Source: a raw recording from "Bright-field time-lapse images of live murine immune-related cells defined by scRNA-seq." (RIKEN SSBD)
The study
The depositors filmed single live mouse cells, isolated each with an automated cell picker, and profiled it by single-cell RNA sequencing, which gave its type. One set covers three cell lines (T cell, leukemia, hematopoietic progenitor); another covers primary blood CD4+ T, CD8+ T and B cells. No treatment, stimulus or control is recorded; medium, temperature and substrate are unknown.

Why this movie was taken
It is one of many recordings linking a cell's bright-field appearance to its sequenced type. This cell was assigned to the hematopoietic progenitor line; the three lines were apparently imaged as a mixture (inferred from the file name). Single panel, greyscale transmitted light, Nikon Ti2-E, 20x objective, one focal plane, no fluorescent marker; brightness is optical contrast and depends on focus. 30 frames, 1 min apart, 0 to 29 min. The field is a 32 x 32 µm crop, enlarged 4x to 0.08 µm per pixel, with fixed contrast. The crop appears to be re-centred on the cell in each frame (inferred), so travel across the dish cannot be read.

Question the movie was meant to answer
What do the outline, size and internal texture of this cell look like over 29 min, and do they change?

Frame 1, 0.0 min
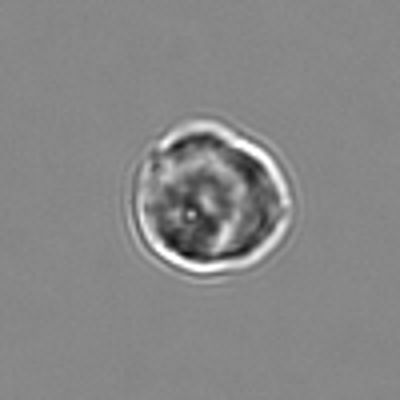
This is a single mouse cell, assigned by its RNA profile to a hematopoietic progenitor line, the kind of cell that divides and retains the capacity to produce blood cells. Such cells usually grow in suspension or weakly attached. A contractile actomyosin cortex under the membrane pulls them toward a sphere, and local changes in cortical tension or in membrane-cortex attachment let the surface bulge, fold or extend. Inside, a large nucleus typically leaves only a modest rim of cytoplasm for mitochondria and vesicles. No stimulus is recorded, so the film tests how steady this resting architecture is over half an hour, with refractive index as the only contrast.

The cell now looks intact and nearly round, about 12 µm across, with a sharp continuous edge except for two breaks. Its cortex is not uniformly tense: one shallow lobe bulges out beside a notch, and the opposite flank narrows to a blunt corner, suggesting a surface already being remodelled. A pale curved band separates a rounded interior from a darker crescent of peripheral material; it may be the nuclear boundary or a surface fold, which one focal plane cannot settle. A small refractile body is probably a lipid droplet or vesicle. I see no division furrow and no fragmentation suggesting death.

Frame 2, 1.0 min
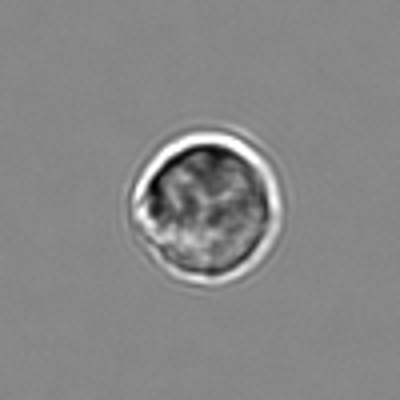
The cell has rounded up within a minute, so the surface relief at the start was transient. The lobe, its notch and the blunt corner are gone, leaving a nearly circular outline about 12 µm across with only a small kink on one flank. Cortical actomyosin probably pulled the bulges back in; in other cells, blebs and small lobes retract in about this time. The outline narrowed slightly along the axis of the former corner, which fits a change of shape without requiring loss of volume.

The interior looks rearranged as well: the curved pale band and the refractile body are no longer recognisable, replaced by a mottled texture and an oblique pale band running in from the kink. Such a complete change suggests that the weakly held cell also rolled or shifted in focus, which could hide a lobe rather than retract it. The band's disappearance leaves open whether it was a surface fold or the nuclear edge.

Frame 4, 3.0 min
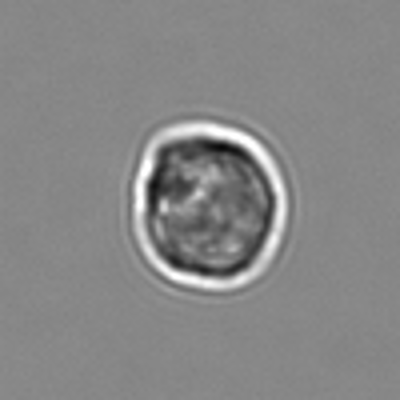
The progenitor turned in place while it changed shape, so the new outline is not all cortical deformation. Between 1 and 2 min its interior matches best after a turn of about 60° in the plane of view, and the kinked margin of 1 min was probably carried round with it as the flattened flank of a broad oval. This supports the rolling suspected a minute earlier. A weakly held cell can pivot on a small contact, pushed by the medium or by its own cortical forces; nothing here separates these.

The outline went from round to oval during the same turn, so some real deformation or tilt was added, and uneven actomyosin tension could supply it. By 3 min the long axis lay in another direction, with a blunt shoulder beside a shallow indentation, and the cell measured roughly 12 by 13.5 µm. The slightly larger outline probably reflects flattening or rotation more than growth, which is too slow for two minutes, and the broader edge halo hints at a focus change.

In this second minute the interior cannot be matched securely at any angle. A broad pale patch gave way to a dark wedge under the indented flank and a small refractile spot near the membrane, possibly a vesicle or a fold, so the cell may also have tilted. The continuous edge shows no furrow or fragmentation.

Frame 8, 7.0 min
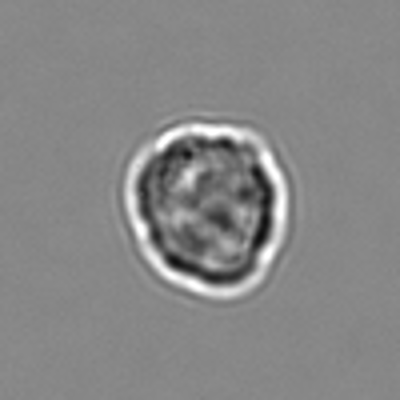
The progenitor's cortex is actively deforming, and at last this can be separated from rolling. Between 5 and 7 min, three internal features kept roughly the same arrangement: a small dark granule near the membrane, a pale patch beside it, and a larger dark spot deeper in the cell. Over those same two minutes the outline went from a smooth oval to an angular shape and then to a scalloped edge, so the surface was changing around a largely unrotated interior. Rolling may still explain the earlier reshuffling up to 4 min.

The deformation also became finer. A single blunt corner at 4 min smoothed out and another formed at 6 min; by 7 min several bumps, roughly 1–2 µm wide, indented one end and the adjoining flank. Patchy actomyosin contraction, small blebs or actin ruffles could each produce this. The cell remains about 13 by 14 µm with no fragments, so surface remodelling is likelier than death. The deep dark spot could be a nucleolus, but bright-field cannot confirm it.

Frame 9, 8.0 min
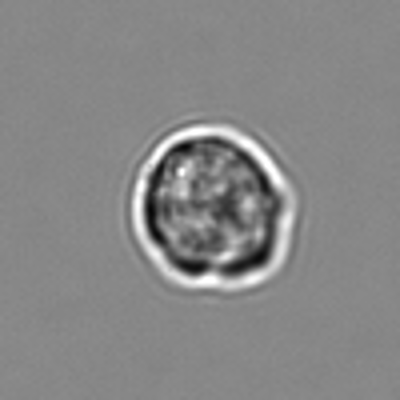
The progenitor smoothed one region of its surface while folding another, so its cortical deformation is local and turns over within about a minute. The scalloped end has become a smooth arc, a blunt point now projects from the adjoining flank, and a narrow notch has formed at the opposite end. The deep dark region and the pale patch keep roughly their places, so a large roll is unlikely and these are probably real surface changes. Local contraction or buckling of the cortex could make the notch, while relaxation or a small protrusion could make the point; without an actin marker I cannot choose.

The cell also became rounder, about 13 µm each way, having shortened slightly along its former long axis. The notch is shallow and one-sided, so it is not evidence of a cleavage furrow. The dark granule is no longer distinct and a bright spot sits nearby; with finer interior texture, a small focus shift could explain this without organelle movement.

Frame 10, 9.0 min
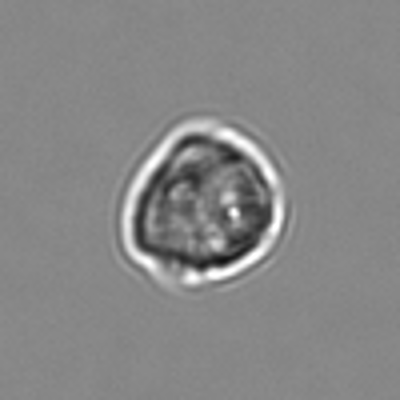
The progenitor has changed from nearly round to a rounded triangle, so its resting surface still has no stable shape after nine minutes. The notch and the point on the flank are both gone as recognisable features. Two flanks have straightened, meeting at a blunt apex, and a faint lobe about 2 µm wide now protrudes past the edge between one corner and the opposite end. Its low contrast suggests a thin or organelle-poor protrusion, such as a small bleb or ruffle, or one lying partly out of focus. Uneven cortical tension could straighten the flanks while cytoplasm pushes out where the cortex is weaker.

The interior reorganised too: the deep dark region is lost, a curved dark band has appeared, and a refractile spot sits about 5 µm from the earlier one. If it is the same body, rolling is likelier than organelle transport, so this reshaping is weaker evidence for deformation than that at 5–7 min. Overall span remains about 13 µm, with no furrow or fragments.

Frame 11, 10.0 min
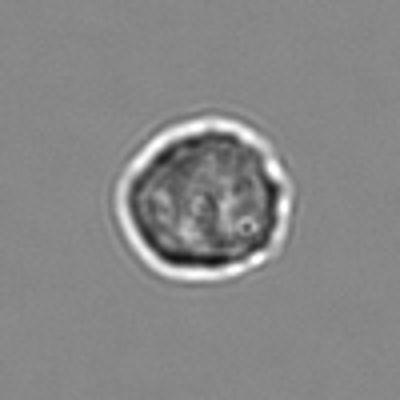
The progenitor withdrew the relief of one surface region and roughened another within a minute. The apex has broadened into a smoother arc and the faint lobe is no longer visible at its old site. The flank nearest the refractile body, smooth at 9 min, now carries two or three bumps about 1–2 µm wide, with a pale low-contrast bulge at one end. In other suspended cells, local cortical weakening lets small blebs or folds form while contraction flattens older ones, which probably fits here.

A small body, dark-centred with a bright ring, lies about 1.5 µm from the earlier bright spot. It could be the same droplet or vesicle, its contrast reversed by a shift through focus. If so, in-plane rotation did not simply carry the lobe round to the new bumps, though tilting remains possible because the other texture has changed. The cell spans about 13 by 14 µm, and its continuous edge argues against fragmentation.

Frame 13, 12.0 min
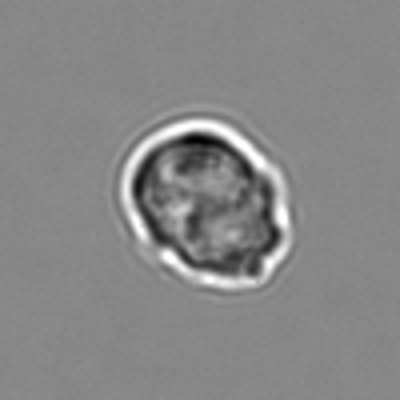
The progenitor has taken on a lopsided shape, with one smooth, rounded end and one folded, angular end, and it turned slowly in place as it did so. The bumps from 10 min had largely smoothed by 11 min as another flank flattened and developed a small break. By 12 min the cell had lengthened to about 12 by 14.5 µm. That break remained as a clearer step, another had appeared across the cell, and a notch cut between the corners of the rough end.

The interior kept its arrangement through both minutes while turning about 12–18° per minute, and the break moved round in the same sense. Turning therefore accounts for part of the new direction of the long axis, but a slow turn cannot make the cell longer or fold one end, so the cortex, too, was deforming. Stronger contraction around the rounded end could push cytoplasm toward a weaker, blebbing end; actin-driven ruffling could look similar. This resembles polarity in motile leukocytes, but neither migration nor a front can be read here. The paired steps are shallow and do not establish a cleavage furrow. A tiny dark and bright body near the margin at 11 min may have been the ringed body; it is not distinct at 12 min.

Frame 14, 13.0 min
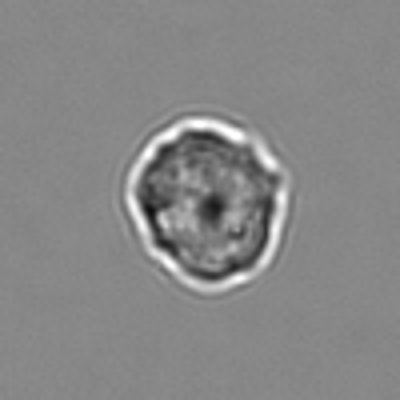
The progenitor gave up its lopsided shape within a minute, so the 12 min contrast between a smooth and a folded end was a passing state, or at least did not keep its direction. The angular end has been replaced by a smoother arc, and the side that was smooth now carries shallow facets and bumps. A notch and a small pointed corner remain on one flank and a shallow step on the opposite one. Shortening along the long axis to a span of about 12.5 by 13.5 µm fits contraction around the protruding end, with cytoplasm redistributed inside, though tilting could also foreshorten the cell.

A pale patch and a small bright spot near their earlier places fit a small turn of about 20°. A turn of roughly 150° would fit the interior about as well and the outline slightly better, carrying the rough end to the other side, so the exchange of smooth and rough ends need not be remodelling. Between the pale patch and the bright spot a dark spot about 2 µm wide now stands out near the centre, perhaps the earlier streak. It could be a nucleolus, an inclusion or a surface dimple, sharpened by a focus change. The opposing indentations have not deepened into a furrow.

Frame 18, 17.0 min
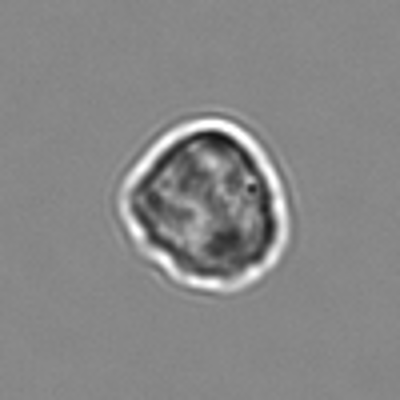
The progenitor passed through a full cycle of roughening, smoothing and renewed deformation, so its cortex neither settles nor progresses toward one shape. By 14 min it was strongly angular, with several corners and a notch. These flattened over two minutes into a smooth oval about 12 by 14 µm, and by 17 min it had become a rounded triangle with a blunt apex, two smooth flanks and fine bumps along another flank. Alternating cortical contraction and relaxation probably drives this.

A small ringed body, perhaps a vesicle or lipid droplet, stayed near one place on the margin from 14 to 15 min, then moved along it by about 2.5 µm in the next minute and 3.5 µm in the one after, roughly 80° around the cell. The rest of the interior turned the same way, but by only about 25–45° in total, so turning of the whole cell carried the body part of the distance. A larger dark region did not follow the turn from 16 to 17 min, shifting about 1.5 µm outward instead. Motor-driven transport or cytoplasmic flow could supply the remainder, but so could an out-of-plane roll, in which structures at different depths move by different amounts. Some of the new outline may therefore be a different view of the cell. Its edge remains continuous, without a furrow or fragments.

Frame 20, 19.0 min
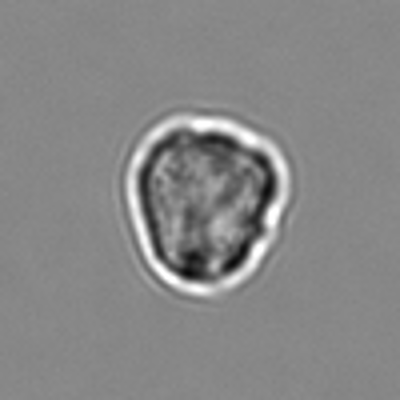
The progenitor remodelled its cortex first around a nearly stationary margin, then changed so completely that rolling probably contributed. From 17 to 18 min the ringed body stayed within about 0.5 µm, ending its rapid travel, while the pointed corner on the opposite side withdrew and a notch and a step broke that flank. Local contraction and folding of the cortex fit best, because a general roll should have carried the body along. The large dark region nevertheless shifted about 2 µm inward, so the interior may have flowed, or the cell may have tilted about an axis near the body.

By 19 min the formerly indented flank is smooth, and a notch about 1–2 µm wide sits below a rounded shoulder on the other side. The ringed body is no longer distinguishable, and dark material now lies at one end, possibly the same region. The cell spans about 12.5 by 14.5 µm. Its one-sided notch is not a furrow, and its margin remains intact.

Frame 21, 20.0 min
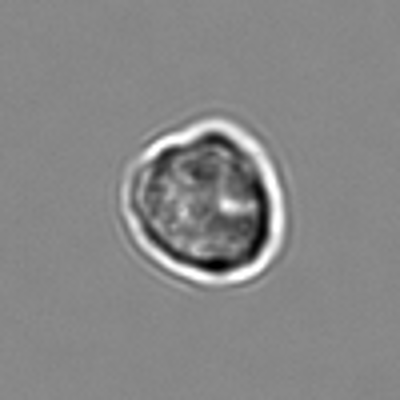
The progenitor has contracted along its long axis and shifted its surface relief to the other side, so its cortex is still turning over within a minute. It shortened from about 14.5 to 13 µm while its width stayed near 13 µm, which could be true rounding or foreshortening by a tilt. The notched flank is now a smooth arc, and a blunt apex with a shallow saddle beside it has formed at the end farthest from the earlier dark material. Next to the saddle, a faint double contour encloses a rim about 1 µm thick, probably a shallow organelle-poor bleb or a thin fold.

A bright bar about 2–3 µm long has appeared just inside the flank that held the notch. It may be that crease, carried onto the cell's upper or lower face by a partial roll or pinched into a fold; an elongated vesicle is also possible. The interior is otherwise too rearranged to match, so rolling probably contributes. The saddle is one-sided, not a cleavage furrow.

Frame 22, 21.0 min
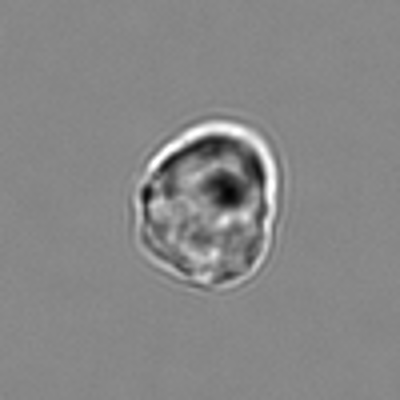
The progenitor has split its outline into two unlike halves, so its cortical relief has been redistributed again within a minute. The apex and saddle have smoothed into a tight dome, while the opposite half, strongly outlined at 20 min, now has a faint, partly doubled edge, as if it had thinned or tilted out of the focal plane. The cell narrowed from about 13 to 11.5 µm and lengthened slightly to 13.5 µm. Contraction around the dome could push cytoplasm into a softer, bulging half, although tilting would look similar.

A dark body about 3 µm wide has appeared in the domed half. Two bright spots beside it lie about 1 µm from the former bright bar, probably its remnants, so a large roll seems less likely than at 20 min. The dark body could be a dimple or bleb on the upper or lower face, or a nucleolus or inclusion coming into focus. Shallow steps interrupt both flanks where the halves meet, but they do not form a cleavage furrow.

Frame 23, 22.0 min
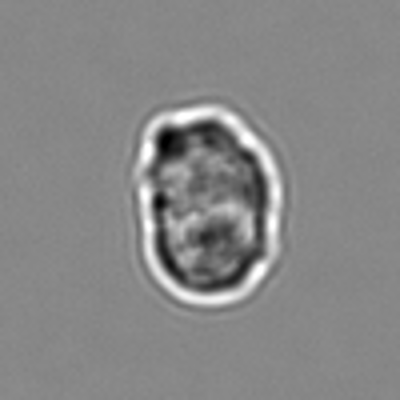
The progenitor has become a long, narrow capsule, its most elongated form so far, growing from about 13.5 to nearly 16 µm while staying about 11.5 µm wide, and it probably also swung round in place. The interior matches that of 21 min best after a turn of roughly 135°. The dark body flanked by bright material, which sat in the domed half, would then be the dark patch now lying about 4 µm away in the opposite half, still behind a smooth, rounded end. On this reading the tight dome persisted and changed direction, and the half that was faint became the blunt, cornered end with its shallow saddle and dark-filled corner.

That once-faint half now has a strong, continuous margin, so it had not permanently thinned or lost its membrane. This favours the tilt proposed then: the cell probably settled with its long axis nearer the focal plane as it turned. Cortical constriction could also lengthen it, and a focus shift exaggerates the gain, because the edge halo widened greatly and the dark inner margin lengthened by less than 2 µm. Against the large turn, a small dark granule and a break lie on the same flank as at 21 min, though these could be new. A notch has cut one flank near the rounded end, so the cortex probably also folded. No paired waist indentation suggests cleavage.

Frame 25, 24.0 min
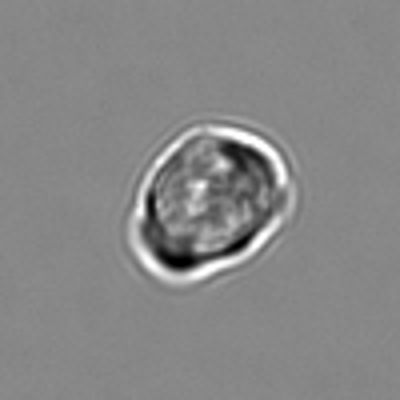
The progenitor pinched one flank and then abandoned both the pinch and its long capsule form, so the elongation was transient. At 23 min it was still nearly 16 µm long, but its blunt end had pushed out an angular shoulder above a sharp notch. The break on the opposite flank held its place, so this first step was probably real local contraction or folding with cytoplasm bulging beside it. Although the notch and break lay almost across from each other, both were gone a minute later, which argues against a cleavage furrow.

By 24 min the cell had shortened to about 14 µm along a new, oblique axis. The interior is rearranged, so rolling or tilting probably joined any contraction. A finely textured rounded body now fills most of the cell, with dark material crowded into a lobe at one end. The body could be the nucleus, with cytoplasm displaced around it. A faint, organelle-poor bulge under 2 µm wide near the opposite end is probably a small bleb. The thinner edge halo suggests a focus shift, so the smaller outline need not mean lost volume.

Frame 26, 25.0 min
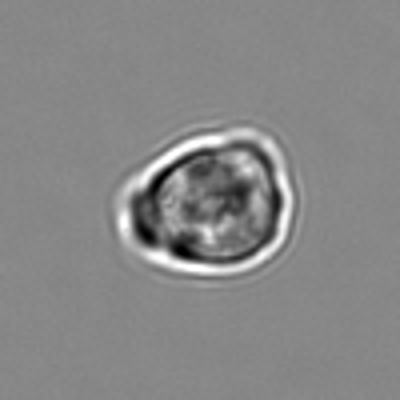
The progenitor kept a two-part layout through this minute, with a rounded body and a smaller lobe at one end, while the surface around them changed. The body still measures about 9–10 µm, and a dark, curved boundary now sets it off more clearly from the lobe, which supports, without proving, the idea that it is the nucleus with cytoplasm gathered beside it. Dark patches within it could be nucleoli or condensed chromatin, but also organelles lying above or below.

The lobe swung by roughly 30° around the body and narrowed, and its dark material is now split by a pale gap. If the cell had simply turned in-plane, the bright internal spots should have followed, and they do not match; tilting or cortical contraction squeezing cytoplasm around the body probably contributed. The faint bulge opposite the lobe is gone, as expected of a retracting bleb, and a new blunt shoulder stands nearby. The lobe resembles the rear of a polarised leukocyte, but no migration can be read. The cell remains about 14 by 12 µm with a continuous edge.

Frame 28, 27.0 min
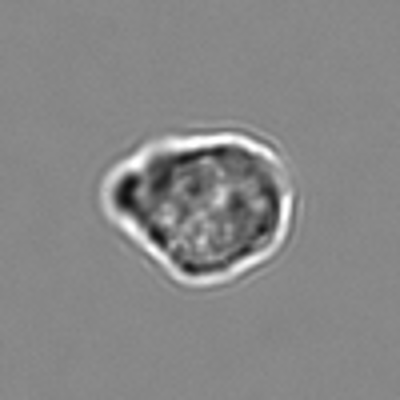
The progenitor rounded its main body and then sent out a lobe again at the same end, so this end has stayed distinct longer than earlier bumps. At 26 min the dark-filled lobe was replaced by a pale, smooth crescent about 1.5–2 µm deep, resting against a nearly circular body about 12 µm across. The body's interior kept roughly its arrangement from 25 to 26 min, without a detectable turn, so the lobe probably did retract or change shape. By 27 min the crescent had given way to a narrow, strongly outlined lobe with dark material, and the cell had lengthened to about 15 µm. This sequence fits a bleb, first organelle-poor, then filled by cytoplasm as cortex re-formed beneath its membrane; in other cells such a cortex forms within about half a minute (PMC4632591). In the second minute a lobe that tipped back into focus would look similar.

At 26 min the crescent lay outside the cell's own rounded margin, which weakens my reading of the curved boundary at 25 min as nuclear: it may be the neck between cell body and lobe. The other flanks became faceted by 27 min, suggesting uneven cortical tension. The interior is rearranged by then, so rolling may contribute, and no migration can be inferred.

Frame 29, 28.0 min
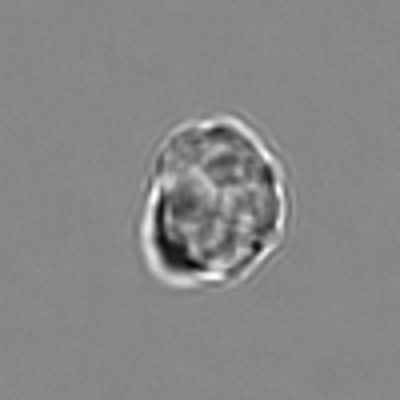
The progenitor has drawn in its narrow lobe but stayed elongated, with its long axis now lying about 75° from its former direction. The old 15 µm axis measures about 11.5 µm, while the cell spans nearly 14 µm crosswise, so it is slightly shorter overall but no rounder. Dark material forms a crescent up to 2–3 µm thick against one flank, roughly 40–50° around from the former lobe. Cortical contraction could have squeezed the lobe's cytoplasm back along the cell body. The outline alone would fit a turn of about 70°, carrying a shortened lobe with it, and a lobe tipped partly along the optical axis would look similar.

A small dark granule near the opposite margin, if it is the one seen at 27 min, shifted about 1.5 µm in the opposite sense around the cell. In-plane rotation alone would then not explain the change. The rest of the texture cannot be matched, so tilt probably contributes; the thinner halo over much of the edge suggests some focus change too. The crescent meets the faint adjoining flank at a one-sided step, while a flat facet has formed beside the granule. Neither resembles a furrow, and the cell shows no fragmentation.

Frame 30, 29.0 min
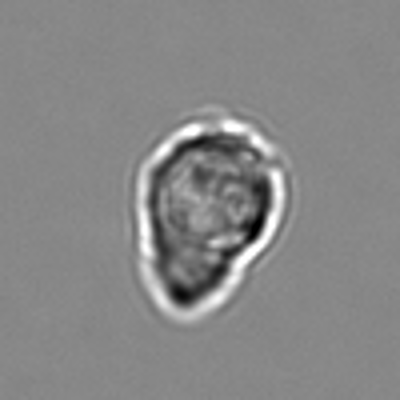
The progenitor has pushed out a tapered lobe again within a minute, ending the film as a pear-shaped cell about 15–16 µm long and still roughly 11.5 µm wide. The lobe forms on the side where the dark crescent lay, and dark material now fills its tip, so contraction around the main body probably squeezed that cytoplasm outward. A lobe tipping back into the focal plane would look similar, and the thicker halo suggests a focus shift that exaggerates size.

A finely textured rounded body, about 8–9 µm across, sits behind the lobe within a darker rim. This again fits a nucleus surrounded by cytoplasm, without proving it. A bright bar nearly 3 µm long at the neck may be a membrane fold, like the bar at 20 min. The flanks indent unequally there, and similar lobes have come and gone, so division is not established. Over 29 min, the intact cell repeatedly reshaped its outline without sustained growth or a stable polarity.

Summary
This single cell, assigned to a hematopoietic progenitor line, stayed intact while its outline changed almost every minute. In such weakly attached cells, a contractile actomyosin cortex pulls toward a sphere, and local differences in tension or membrane attachment let folds, blebs and lobes form and retract. That machinery was not labelled here, so its role is inferred. The cell began nearly round with one lobe (0 min) and rounded up (1 min), then probably turned about 60° in place (1 to 2 min). Between 5 and 7 min its outline roughened while the interior held its arrangement, the clearest case of true deformation rather than rolling. Angular, triangular and smooth forms then alternated (9 to 20 min), with slow turning of the whole cell from 10 to 12 and 15 to 17 min. The later forms were more elongated: a capsule nearly 16 µm long (22 to 23 min), reached partly by a probable turn of roughly 135°, a shorter body with a dark-filled lobe (24 to 25 min), a pale crescent replaced by a narrow lobe (26 to 27 min), a shorter cell lying along a new axis (28 min), and a tapered lobe (29 min). Rolling, tilting and focus shifts therefore account for part of the apparent reshaping, especially where the internal texture changed completely. No division or fragmentation was seen.

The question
The movie answers partly. Outline is answered clearly: it changed repeatedly, from nearly round (0 and 1 min) to a rounded triangle (9 and 17 min), a capsule (22 min) and a pear shape (29 min). Length was on average about 1.1 times width up to 20 min and 1.3 times from 21 min. Size is answered less well: the cell spanned about 11.5 to 16 µm depending on axis, with no sustained growth, but apparent area rose and fell with the width of the edge halo, so much of its variation is probably focus, and one plane cannot give volume. Internal texture was mottled, with occasional granules or ringed bodies (10 and 14 to 18 min) and a rounded, possibly nuclear body (24 and 29 min). It kept its arrangement over some intervals (4 to 8, 10 to 12, 25 to 26 min) and could not be matched over others, where true rearrangement and a change of view cannot be separated. One cell cannot show what is typical of its type: another cell of this line stayed compact yet changed its outline as much each minute, another kept a long lobe for all 29 min, and a T-line cell also reshaped.

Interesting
1. Dark-filled lobes appeared repeatedly from 24 to 29 min, after mostly smaller relief. This could mean intermittent polarisation, or a response to handling or imaging. A second cell of the line carried such a lobe from its first frame, so the line can form them without a long exposure to imaging. I am moderately sure of the lobes, unsure of the cause. Live actin and myosin reporters, myosin inhibition, uncropped tracking and varied light dose would help separate these.

2. A dark-filled lobe became a pale crescent at 26 min while the interior held its place, and a dark-filled lobe returned at 27 min. The crescent may be a bleb later filled by cytoplasm, but tilt could mimic the second step; my confidence is low to moderate. Membrane and actin labels, imaged in three dimensions every few seconds, would show whether cortex re-forms beneath the membrane.

3. A ringed body moved about 3 µm per minute along the margin (15 to 17 min), then nearly stopped (17 to 18 min). The cell turned the same way, explaining up to about half of the movement; motor transport, cytoplasmic flow or an out-of-plane roll could explain the rest. I am confident of the displacement but not the mechanism. Lipid and vesicle dyes, a nuclear label as rotation reference, and microtubule depolymerisation would test this.

